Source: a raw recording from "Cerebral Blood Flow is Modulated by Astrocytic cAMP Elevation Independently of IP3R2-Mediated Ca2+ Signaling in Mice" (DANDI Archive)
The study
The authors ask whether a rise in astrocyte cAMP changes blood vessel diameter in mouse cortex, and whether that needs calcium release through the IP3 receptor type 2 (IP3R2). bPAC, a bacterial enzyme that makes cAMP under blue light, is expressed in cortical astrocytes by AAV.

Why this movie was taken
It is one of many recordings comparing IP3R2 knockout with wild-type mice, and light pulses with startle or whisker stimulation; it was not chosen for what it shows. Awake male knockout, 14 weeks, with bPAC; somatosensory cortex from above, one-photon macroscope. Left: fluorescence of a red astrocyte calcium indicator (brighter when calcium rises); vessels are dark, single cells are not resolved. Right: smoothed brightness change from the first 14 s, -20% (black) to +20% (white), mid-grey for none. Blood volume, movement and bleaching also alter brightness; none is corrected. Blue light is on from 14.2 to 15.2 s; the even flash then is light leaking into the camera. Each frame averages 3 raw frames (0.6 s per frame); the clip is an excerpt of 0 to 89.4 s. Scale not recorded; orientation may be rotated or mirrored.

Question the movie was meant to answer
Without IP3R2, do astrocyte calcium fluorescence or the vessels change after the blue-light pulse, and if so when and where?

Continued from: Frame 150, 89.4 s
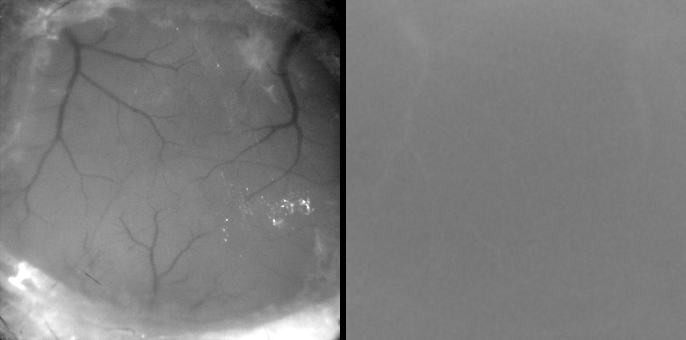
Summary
Astrocyte endfeet wrap cortical vessels and could influence smooth muscle. In this knockout, light-activated bPAC should raise astrocyte cAMP without IP3R2 calcium release, although nothing here reports cAMP. Before the pulse, the vessels went through one shallow swing of under 1%, and the tissue varied by about 1.5%, probably from blood content and slight movement. Leaked light masked the calcium indicator at 14.4 and 15.0 s. Once it ended, the cortex brightened further, peaking at 17.4 s at 3.6% on average and nearly 6% locally, more than twice any earlier swing, and was within about 1% of baseline by 21.6 s. All three vessel trees darkened briefly at 18.6 to 19.2 s, consistent with added haemoglobin, and faded by 20.4 s. From 27 s the tissue mostly sat 1 to 2% below baseline without declining further, so capillary blood or lower calcium fits better than bleaching. Small vessel swings continued to the end. No vessel visibly changed width, but the left-hand tree averaged 2 to 3% wider from about 21 to 52 s.

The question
The movie answers partly. Without IP3R2, astrocyte fluorescence does rise after the pulse: 1% on average at 15.6 s, 3.6% at 17.4 s, gone by 21.6 s. A second trial in this mouse and two other knockouts also brightened, by about 3 to 11%, and so did one wild type, by about 3.5%, so the rise follows the light and does not need IP3R2. Growth for 2 s after the light went off argues against dye photoactivation, which decays within about a second in R-GECO1 (PMC3586699). In a startle session of this mouse, averaged over 2 s and detrended, brightness varied by little more than 1%, which makes arousal alone less likely. Whether the rise is calcium remains unproven, since no recording without bPAC was available and blood was not corrected. The vessels show brief darkening at 18.6 to 19.2 s, no larger than the pre-pulse swing. The slight left-tree widening was absent from the right-hand and lower trees and was under 1% in the second trial, so a sustained dilation by cAMP is not established.

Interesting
First, the post-pulse brightening was strongest around the left-hand tree, yet the other four light-pulse recordings, from this mouse and three others, share nearly the same pattern. It therefore probably maps how blue light was delivered, or the optics, rather than local astrocyte biology. The bony margin followed the cortex at about a fifth to a third of its size, as it did in later swings, perhaps by scattered light. Confidence is moderate. Move the blue beam, and repeat in knockouts lacking bPAC with haemoglobin correction.

Second, vessel brightenings at 28.8, 42.0, 55.2, 69.0 and 82.8 s recurred every 13 to 14 s, more regularly than chance fluctuations of similar smoothness would give. The second trial in this mouse lacked that rhythm. Arousal, fidgeting or slow vasomotion could move blood and brain together. Confidence that they recur here is moderate; confidence in the cause is low. Record pupil, whisking and locomotion, with reflectance imaging and motion tracking.

Third, the trees moved together but the left tended to stay darker and slightly wider than before the pulse from about 21 to 52 s, while the right-hand trunk did not. Local blood regulation could differ, but tilt could mimic this. Confidence is low. Label plasma and measure individual arterioles and veins with two-photon imaging.

